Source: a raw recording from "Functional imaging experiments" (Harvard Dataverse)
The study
Two-photon imaging of one mushroom body output neuron type per fly (MBON03, MBON04 or MBON22) in 27 head-fixed adult Drosophila on an air-supported ball. Five 5-min trials per fly: alone, second fly out of sight in a waiting room, second fly just let in, and 1 h and 2 h later.

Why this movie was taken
It is one recording of many, trial 4 of 5 for one female, inferred from the label "iso" to be single-housed; a second fly had entered 1 h earlier and was still present. The alone trial is the control. MBON03 (beta'2mp) neurites express GCaMP6s and tdTomato. Three panels show one field: top, GCaMP6s (green, calcium); middle, GCaMP6s dF/F, black (0 or less) to pale yellow (3 or more), relative to each pixel's 20th percentile, with dim pixels damped; bottom, tdTomato (magenta, calcium-insensitive). Single plane, 0.311 µm/pixel, orientation unknown; 300 frames 1 s apart, each a mean of 8, rigidly aligned and smoothed; edges filled by reflection. No timed stimulus; walking and encounters are not shown. Focal drift, deformation and bleaching are uncorrected, so changes shared with tdTomato may not be calcium. The authors excluded the first minute because laser-scanning onset appeared to affect fluorescence.

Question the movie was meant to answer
What is the calcium activity of MBON03 neurites in this trial, and does it differ from the same fly's other trials?

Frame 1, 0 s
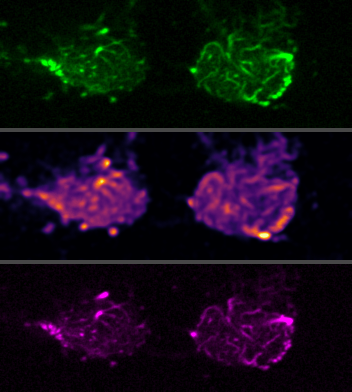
The system is MBON03, a mushroom body output neuron known from other work to be glutamatergic, with dendrites in the β'2mp compartment of the horizontal lobe. There it pools input from many cholinergic Kenyon cells, and learning can raise or lower its odour drive, so its firing can carry learned value. Activating it together with its M4/M6 relatives repels flies (PMC4416108), although narrower drivers that label fewer of them did not significantly do so (PMC4273436). The experiment asks whether an hour of company changes its activity in an apparently single-housed female, a question that needs her alone trial for comparison.

The plane cuts two dense meshworks of fine neurites, probably the left and right β'2mp arbors on either side of the midline, with thicker processes and bead-like swellings along their margins. Each hemisphere has one MBON03, which arborizes in the opposite lobe (PMC4273437), so the two meshworks probably belong to two sister neurons. tdTomato outlines nearly the same branches as GCaMP6s, so much of the GCaMP6s pattern reflects where neurite lies in this plane.

Both arbors start above their own low baseline, moderately throughout, with the strongest dF/F in swellings along the lower rim of one arbor. That rim exceeds the tdTomato-brightest branches, so dF/F is not simply tracking the amount of neurite. Calcium may be raised, but scanning has just begun, and onset effects, bleaching or focal drift could also lift this first frame.

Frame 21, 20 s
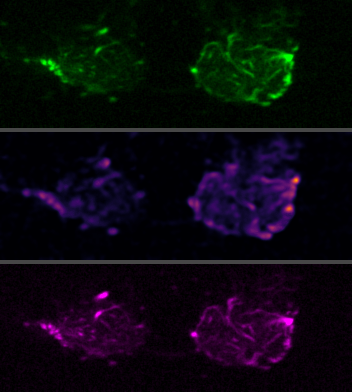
MBON03 calcium probably rises briefly in both arbors and then subsides in two steps. GCaMP6s dF/F climbs across both meshworks by 2 to 3 s, most strongly in the more compact arbor, and is clearly falling by 7 s, while tdTomato barely changes. A rise shared by many branches on both sides suggests common drive, perhaps Kenyon cell input or a change in behavioural state, though neither is shown and scan onset remains a rival cause.

From 10 to 17 s the brain is shifted in depth: a thick process enters the compact arbor in tdTomato too, and the other arbor loses its row of marginal swellings. That process's intense dF/F is therefore mostly new neurite in the plane. Within this shifted plane, however, the sparser arbor's fine branches brighten again from 10 to 12 s, by about a quarter relative to tdTomato, while the compact arbor gains little. A second, smaller calcium rise on one side is likely.

By 20 s the earlier branches are back and tdTomato has lost only about a fifth since 3 s, yet dF/F is far below its early level in both arbors, lowest in the sparser one. Calcium has fallen toward baseline, with some bleaching added.

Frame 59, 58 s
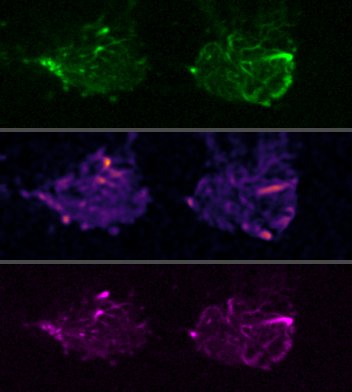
MBON03 probably fires several brief bursts, mostly stronger in the sparser arbor. GCaMP6s dF/F rises through the fine branches of both arbors to a peak near 28 s, and by 39 s it is low again. Frames at 26 and 39 s cut nearly the same branches at similar tdTomato, so calcium entry and clearance explain this better than depth. A bout well after the start makes scan onset less likely as the only source of such rises, though this is still the minute the authors excluded.

The hot spots mostly report movement: the thick process at 33 s and the rim swellings at 45 s brighten in tdTomato too. At 45 s a fine neurite spans the gap between the arbors, probably a midline-crossing branch brought into plane.

At 48 s the sparser arbor brightens by about a third over its 41 s level in a matched plane, while the compact arbor hardly changes, so this rise is largely one-sided. After a dip at 52 to 53 s, the sparser meshwork climbs again by about a third to 56 to 57 s, the compact one less. tdTomato stays nearly constant across this second climb, so calcium entry explains most of it. The two sides may share a drive but not its strength.

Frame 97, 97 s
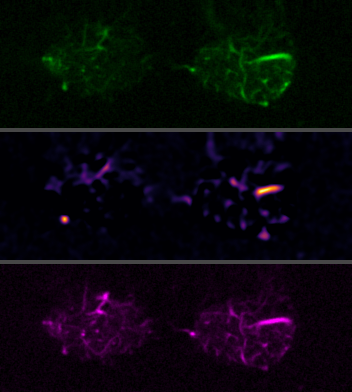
MBON03 fires two bouts, near 62 and 76 s, and then enters a long quiet state, the clearest such switch so far and the first past the excluded opening minute. After the 62 s peak the sparser arbor's GCaMP6s dF/F falls to a low level by 67 s, while the compact arbor keeps a modest signal to about 70 s. tdTomato shows nearly the same branches at 64 and 67 s, so firing probably slackens first on one side. Both arbors are dim at 74 s, then rise together by about a third within two seconds in an almost unchanged plane. This is calcium entry, not depth.

By 83 s dF/F has dropped steeply, and by 90 s the sparser arbor is nearly at baseline. tdTomato shows nearly the same branches at 64 and 90 s, so the fall is probably calcium clearing as firing slackens.

At 71 to 72 s the plane differs: a continuous midline process and rim hot spots appear in tdTomato too, supporting a branch linking the two sides, though the sparser meshwork also brightens there.

At 97 s the plane shifts again and a thick process enters the compact arbor. GCaMP6s stays weak in the sparser arbor despite clear tdTomato branches, so quiet persists there.

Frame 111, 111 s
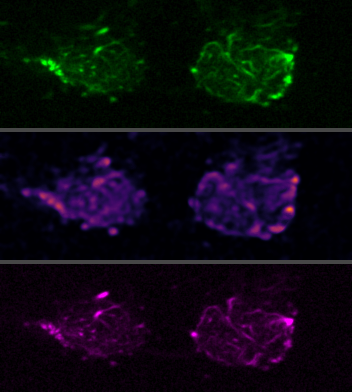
MBON03 stays quiet until about 108 s, then switches on in both arbors within about two seconds. At 102 to 107 s the sparser arbor is almost at baseline although tdTomato shows its branches clearly, so the lull that began near 83 s has lasted about 25 s. By 110 s GCaMP6s dF/F has risen throughout both meshworks. tdTomato shows practically the same branches at 107 and 111 s, yet GCaMP6s relative to tdTomato has roughly doubled in the sparser arbor and risen by nearly half in the compact one. This makes calcium entry, from renewed firing, far likelier than depth.

The sparser arbor may lead by a fraction of a second. At 109 s it has already covered about two thirds of its rise, the compact arbor about half. The brain shifts in depth at 108 s, just as the rise begins, which makes the lead tentative; the shift could reflect movement accompanying a change in behavioural state, but behaviour is not shown.

The compact arbor's rim swellings have raised dF/F even during the lull, so the fine branches are the better readout of firing.

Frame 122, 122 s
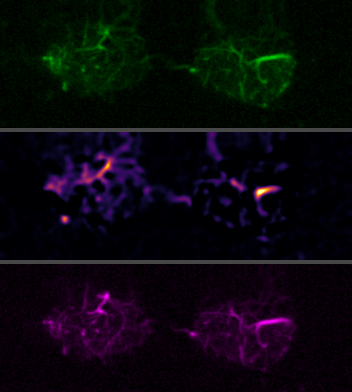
MBON03 ends the bout that began near 109 s, and both arbors fall quiet by about 118 s. The matched planes carry the evidence: by 118 s tdTomato outlines almost the same branches as at 111 s, yet GCaMP6s dF/F has dropped through both meshworks, to near baseline in the sparser arbor, and stays low at 120 s. Calcium clearance after firing slackens explains this best. The sparser arbor's fine branches are still raised at 113 to 115 s, so most of its fall comes between 115 and 118 s, although a plane shift blurs the timing.

The marginal swellings dim too, so they also carry a calcium signal; the compact arbor's lower rim merely stays highest.

At 122 s the plane jumps. The thick process, the sparser arbor's branched trunk and a fine fibre leaving the compact arbor's medial tip appear in tdTomato too, so their intense dF/F is no proof of renewed firing. That fibre is not the lower midline branch seen at 71 s, so more than one neurite probably crosses here. The compact arbor's fine meshwork remains mostly dark.

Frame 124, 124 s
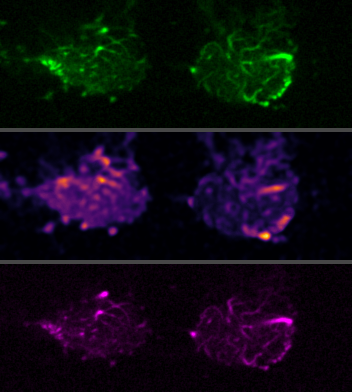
MBON03 probably starts another bout, only about five seconds after the last one ended. GCaMP6s dF/F rises through the fine branches of both arbors between 122 and 124 s, turning the compact arbor's mostly dark meshwork into a continuous, modest signal and lifting the sparser arbor further. The plane is still drifting, so no matched pair isolates calcium here, but tdTomato in the sparser meshwork does not brighten in step, which favours calcium entry over extra neurite.

The sparser arbor again seems to lead: its meshwork is clearly raised by 123 s, while the compact arbor fills in only at 124 s. This fits the lead suspected at 109 s, though unequal depth shifts could mimic it. Both rises follow a plane jump, so a movement or change in arousal might accompany these bouts.

The compact arbor's rim swellings come into plane in tdTomato too, so their strong dF/F is partly focal, and the midline branch largely drops out.

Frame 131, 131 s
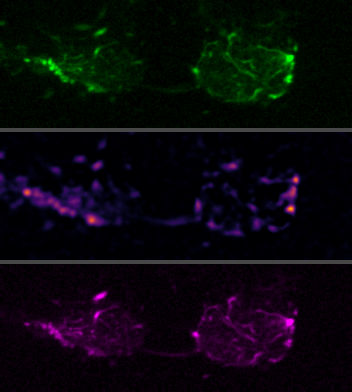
MBON03 ends this bout too, and both arbors fall quiet by about 131 s. The compact arbor's meshwork holds a continuous GCaMP6s dF/F signal at 125 to 126 s, breaks into patches at 127 s, is weak by 129 s and by 131 s is nearly dark between its main branches. tdTomato outlines almost the same branches from 126 to 129 s, so calcium clearing as firing slackens explains this better than depth. It also supports the rise at 124 s having been calcium.

The sparser arbor is already dimmer at 125 s, while the compact arbor is still near its peak. It may therefore lead the decline as well as the rise, though the plane shifts between 124 and 125 s.

The midline branch and the sparser arbor's lower swelling stand out in tdTomato too by 131 s, so their dF/F is largely focal. Bouts lasting only seconds, with brief lulls between, suggest intermittent drive rather than a steady change in tone.

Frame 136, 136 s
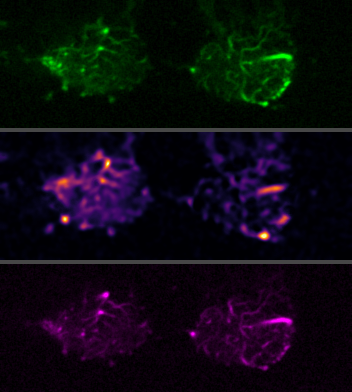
MBON03 probably begins another bout, and the two arbors join it unequally. Both are still quiet at 132 s, then the plane jumps. At 133 s the sparser arbor already has raised GCaMP6s dF/F along its trunk and part of its meshwork, while the compact arbor is almost dark apart from its thick process. tdTomato shows that process and the trunk entering the plane, so their signal is partly focal.

The better evidence follows the jump. From 133 to 134 s dF/F spreads through the sparser meshwork without matching tdTomato brightening, then stays raised to 136 s. The compact arbor's fine branches and rim swellings gain signal more slowly and patchily, although tdTomato changes little from 134 to 136 s. Calcium entry fits this best, with the sparser arbor again apparently leading.

Another rise has followed a plane jump, which strengthens the possible link with movement or arousal but also the worry that depth shapes the apparent lead.

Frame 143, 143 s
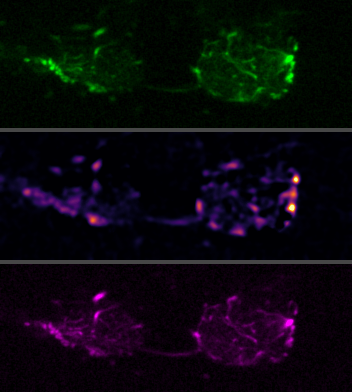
MBON03's latest bout winds down, mainly in the sparser arbor. Its meshwork loses GCaMP6s dF/F gradually from 136 to 138 s and is much weaker by 141 s, although tdTomato shows almost the same branches at both ends. Calcium clearing as firing slackens explains this better than depth. The compact arbor, only modestly active, dims far less. Its fine branches may even gain slightly at 137 s while the sparser side is already falling, so the suspected lead survives in a steady plane, though that gain is near the noise. The two arbors probably receive shared drive with unequal strength or timing.

The brain shifts briefly at 139 s and jumps again at 142 s. The midline branch and rim swellings that stand out by 143 s appear in tdTomato too, so they are largely focal, while the sparser meshwork stays weak. Neither shift has yet been followed by a clear bilateral rise, which weakens the idea that movement reliably starts a bout.

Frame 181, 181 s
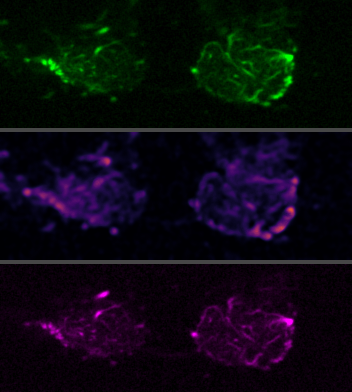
MBON03 fires twice in this interval, with one of its deepest lulls between. The first bout begins at 144 s: GCaMP6s dF/F climbs through both meshworks by 145 s in an almost unchanged plane, with the midline branch in view, so calcium entry explains it. The plane jumps after 147 s, and at 149 s the signal is high again, now mainly in the sparser arbor. By 156 s the plane closely matches 145 s and both arbors are quiet; by 162 s the sparser one is almost at baseline.

The second bout switches on at about 170 s. Within two seconds GCaMP6s relative to tdTomato rises by more than half in the sparser arbor and by about half in the compact one, almost together. At 171 s tdTomato outlines nearly the same branches as at 165 s, when both meshworks were dark, so renewed firing explains this best. Activity sags at 176 to 179 s without ending and strengthens again at 180 to 181 s. This bout has therefore run for more than 10 s, longer than the others since the first minute, perhaps as two merged pulses. The compact arbor's rim swellings brighten too.

The thick process stays intense at 168 s while the fine branches are quiet, confirming that its signal is a poor guide to firing.

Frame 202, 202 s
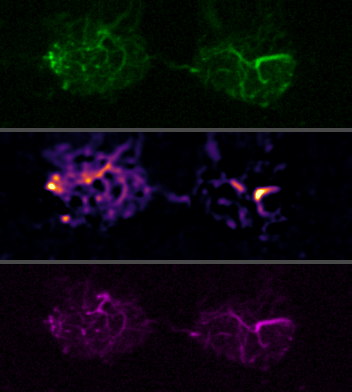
MBON03 ends its long bout and enters a deep lull, then becomes active again unevenly. The decline is bilateral: GCaMP6s dF/F is already lower at 185 s, patchy by 188 s and close to baseline in both meshworks at 195 s. tdTomato shows nearly the same branches at 184 and 187 s, while dF/F falls on both sides, so calcium clearing after firing slackens fits best; the plane at 195 s differs more. The midline branch at 191 s appears in tdTomato too and is largely focal.

From 197 to 200 s the compact arbor's fine branches carry a modest signal while the sparser arbor stays quiet. At 185 s, in a similar plane, both were raised, so the two arbors, probably two sister neurons, can differ in activity, and the sparser one need not lead.

By 202 s the plane has jumped and the pattern reverses: the sparser meshwork is strongly raised, the compact one mostly dark. The sparser trunk and the compact arbor's thick process enter in tdTomato too. Because jumps at 122 and 133 s gave a similar imbalance, the sparser lead I suggested earlier may partly reflect depth and each pixel's baseline.

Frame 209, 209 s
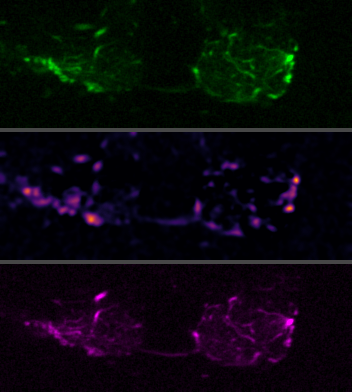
MBON03 is active in both arbors and then falls quiet within about five seconds. At 203 to 204 s, GCaMP6s dF/F forms a continuous signal through both meshworks. It is clearly lower by 205 s, faint by 207 s and nearly gone from the fine branches by 208 s. tdTomato shows almost the same branches at 203, 205 and 207 s, so calcium clearing as firing slackens explains the graded fall better than depth. The indicator's own slow decay probably stretches it, so firing may have dropped sooner.

The imbalance I described at 202 s was probably exaggerated by the plane jump, because the compact arbor's meshwork is raised only one second later. That arbor also breaks into patches first, at 205 s, while the sparser one stays continuous, which argues against a fixed sparser lead.

By 209 s the plane shifts again. The midline branch and the sparser arbor's marginal swellings strengthen in tdTomato too, so their dF/F is largely focal, while both fine meshworks remain mostly quiet.

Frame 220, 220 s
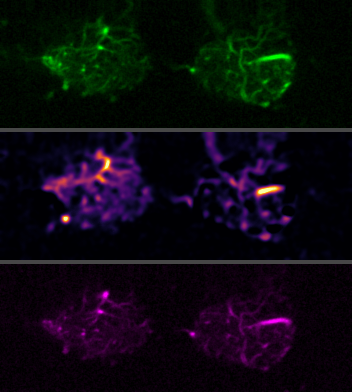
MBON03 switches from quiet to one of its clearest bilateral bouts within two to three seconds. Both fine meshworks stay low to 213 s, even as the plane moves, though the sparser one does not reach its deepest lull. By 215 s GCaMP6s dF/F has spread through the sparser arbor. The plane then returns close to that of 211 s. At 216 s tdTomato outlines nearly the same branches, but dF/F now fills both meshworks and stays raised at 218 s, so calcium entry from renewed firing fits far better than depth. The sparser arbor's marginal swellings also exceed their 211 s level, so they share in the rise.

The compact arbor looks weak at 215 s yet full one second later, after the plane change. This again suggests that depth and each pixel's baseline exaggerate a sparser lead.

At 220 s the trunk and thick process re-enter in tdTomato, so their intense dF/F is largely focal. GCaMP6s relative to tdTomato in both fine meshworks is practically the same as at 215 s in a similar plane, so the bout is still running.

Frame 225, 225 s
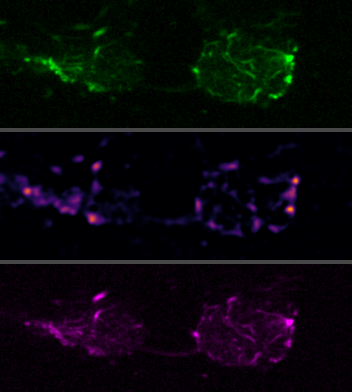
MBON03's bout outlasts 220 s by about three seconds and then ends in both arbors, with the compact one holding on longer. Once the thick process and trunk slide out of plane at 221 s, GCaMP6s dF/F forms a continuous, modest signal in both meshworks.

The sparser meshwork fades from 222 to 223 s, while the compact one stays filled until 223 s and breaks into patches at 224 s. tdTomato shows nearly the same compact branches from 222 to 224 s, and its rim swellings dim too, so calcium clearing as firing slackens fits best there. The sparser arbor's decline began a little earlier, though its plane drifts slightly. The whole bout lasted about 10 s.

By 225 s the fine branches are mostly quiet. The midline branch and marginal swellings on both sides stand out in tdTomato too, so their remaining dF/F is partly focal.

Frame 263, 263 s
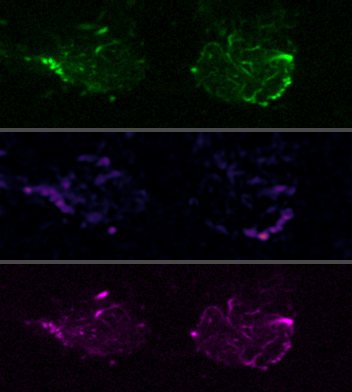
MBON03 fires two more bouts, at about 229 to 236 s and 245 to 250 s, with quiet spells around them. In the first, both arbors rise together and peak near 232 s. At 231 s GCaMP6s dF/F fills both meshworks, at least as strongly in the compact arbor. tdTomato outlines nearly the same branches at 231 and 263 s, yet the compact meshwork falls most and the sparser one less. The rim swellings fade too. Calcium clearing after firing slackens fits best.

The second bout starts at 244 to 245 s and reaches its height by 247 to 248 s. tdTomato shows nearly the same branches at 243 and 247 s, while GCaMP6s relative to tdTomato almost doubles in the sparser arbor, its strongest signal since the opening seconds, and rises by more than half in the compact one. By 250 s the sparser arbor has lost most of that gain; the compact arbor follows a second later, and a faint sparser signal lingers to about 255 s.

The quiet moments at 225, 238 and 257 s share almost one plane, with the midline branch visible in tdTomato, so depth may exaggerate those lulls. The quiet at 263 s, without that branch, shows that the plane alone does not create it.

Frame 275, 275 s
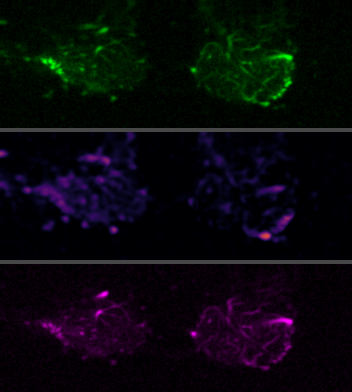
MBON03 sinks into one of its deepest lulls by 269 s, then becomes active again, more in the sparser arbor (the one tapering to a cluster of marginal swellings). The plane changes after 263 s, so that first drop is uncertain, but GCaMP6s dF/F keeps falling from 265 to 269 s while tdTomato stays nearly constant, as expected if calcium is clearing.

The recovery has matched planes too. By 271 s dF/F returns to the marginal swellings and neighbouring meshwork of the sparser arbor while the compact one stays dim; the compact arbor's branches follow by 273 s. No plane jump explains this order, so a sparser lead, or stronger drive there, is credible for this bout. Activity in the plane showing the midline branch means that plane does not require quiet.

At 275 s the plane returns close to that of 263 s, and the sparser meshwork is clearly fuller, the compact one only slightly. Some of the apparent spread since 273 s is probably depth.

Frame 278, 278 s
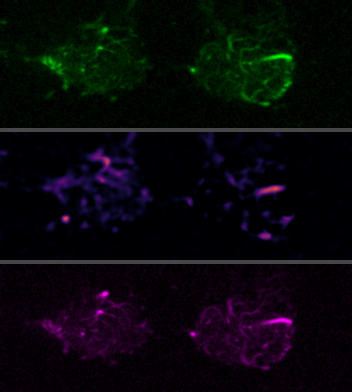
MBON03 probably stays active in both arbors until about 277 s, then begins to quieten. At 276 s the plane jumps and GCaMP6s dF/F rises in the sparser arbor's marginal swellings and neighbouring meshwork, and in scattered branches and rim swellings of the compact arbor. The midline branch appears in tdTomato as well, so the jump accounts for part of this rise. At 277 s the plane drifts only slightly. The sparser arbor's strongest signal falls, while the compact meshwork carries a fainter but more continuous one, so firing may be slackening on one side before the other, though the drift could produce the same difference.

By 278 s the plane has moved back toward that of 275 s. The compact arbor's fine branches are now dimmer than then, despite similar tdTomato, which suggests falling calcium. Its thick process extends further into the plane, so its intense dF/F is largely focal. The sparser arbor keeps patchy signal around its trunk, but its marginal swellings have lost tdTomato too, leaving calcium's share of that decline uncertain.

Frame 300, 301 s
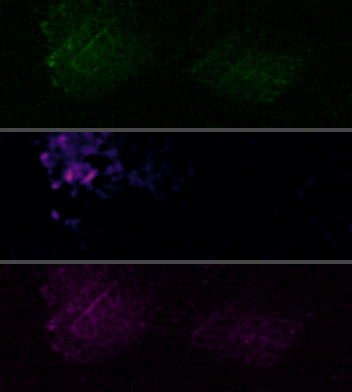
MBON03 settles into a lull as the trial ends, although a large change of plane hides much of it. From 279 to 281 s the brain shifts to a section it has hardly entered before, with a forked process in the compact arbor and a fine fibre crossing toward it from the sparser one, higher than the midline branch seen earlier. tdTomato outlines similar branches at 281 and 292 s, yet GCaMP6s relative to tdTomato in the sparser arbor's fine branches falls by about a fifth, including in a looped branch, and is a little lower again by 297 s. Calcium clearance fits that decline best. The compact arbor is already low and barely changes. The intense marginal swellings and upper branches of the sparser arbor accompany tdTomato in places it seldom occupied earlier, so they are largely focal.

At 286 to 288 s, and again from 297 to 301 s, both markers dim and the branches blur, and between these excursions the forked process returns. The compact arbor's near-absent dF/F at those times cannot show silence. This trial therefore shows intermittent, mostly bilateral bouts lasting seconds, without a clear sustained tone. Whether company caused them needs this fly's other trials, ideally with depth matched using tdTomato.

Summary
MBON03 pools Kenyon cell input in β'2mp, where, as known from other work, dopamine can adjust synaptic strength. The two arbors are probably the left and right sister neurons, since each MBON03 arborizes in the opposite lobe (PMC4273437). They switch between quiet and raised GCaMP6s dF/F, most likely reflecting intermittent firing. The strongest signal, at 2 to 3 s, and smaller rises near 12, 28, 48 and 56 s fall in the excluded minute. Later bouts peak near 62 and 76 s and run at about 109 to 117, 123 to 129, 134 to 141, 144 to 151, 170 to 186, 202 to 208, 214 to 224, 229 to 236, 245 to 250 and 271 to 280 s. Most last 5 to 10 s, one about 16 s. Long lulls separate some of them (83 to 108, 153 to 168 s). Most bouts involve both arbors, so a shared drive is likely, though strength and timing differ. tdTomato shows repeated movement of the brain through the plane and loses about 40% of its brightness by 275 s, so the thick process, trunk and midline branches are poor guides to firing. After 279 s the plane is too different to judge activity well.

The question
The movie answers the first part: MBON03 shows brief, mostly bilateral calcium bouts without a clear sustained tone. The best evidence is pairs of moments with similar tdTomato but different dF/F: 107 and 111 s, 111 and 118 s, 165 and 171 s, 211 and 216 s, 243 and 247 s. This fly's other four trials show similar bouts, including when she was alone. After the first minute, the high (95th percentile) over the low (20th percentile) level of GCaMP6s relative to tdTomato in the sparser arbor is about 1.4 alone, 1.8 with the second fly out of sight, 1.7 just after it entered, 1.8 in this trial and 2.3 an hour later. In the compact arbor it is about 1.3, 1.4, 1.5, 1.5 and 1.5. Bouts are therefore larger here than alone, but most of that difference was present before the second fly entered, so company is not needed to explain it. Time since mounting, imaging depth and having a single fly are not controlled, and a tonic change would be hidden because each movie is scaled to itself. Any effect of company or housing remains untested.

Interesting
1. The arbors sometimes differ. The compact one is active alone at 197 to 200 s, the sparser one brightens almost alone at 48 s, and over the trial the sparser arbor's changes tend to run a fraction of a second ahead, although the best match is still simultaneous. The two sister neurons may share a drive but receive partly separate input. Confidence is low to moderate, because depth shifts mimic imbalance. Volumetric imaging of both arbors, with tdTomato correction and cross-correlation, would test it.

2. Bouts begin within two to three seconds without a timed stimulus, and they also occur in the alone trial, so encounters are not required. They may follow walking, which raises activity across much of the fly brain (PMC10168698), or arousal, or arise within the circuit. I am fairly confident of the bouts, not of their cause. Aligning them with ball motion and fly video, then silencing Kenyon cells or dopamine neurons, would separate these.

3. The brain repeatedly returns to one plane with the lower midline branch in view (71, 143, 225, 238 and 257 s). Quiet often coincides with it, but a bout at 145 s and sparser-arbor activity at 72 s occur there, and across the trial the branch's tdTomato does not clearly track activity. The posture or internal movement it reports is therefore probably not tied to firing. Some bouts follow a plane jump, yet others (76, 144, 271 s) start in a nearly still plane. Filming the proboscis, legs and abdomen during volumetric imaging would test any link.

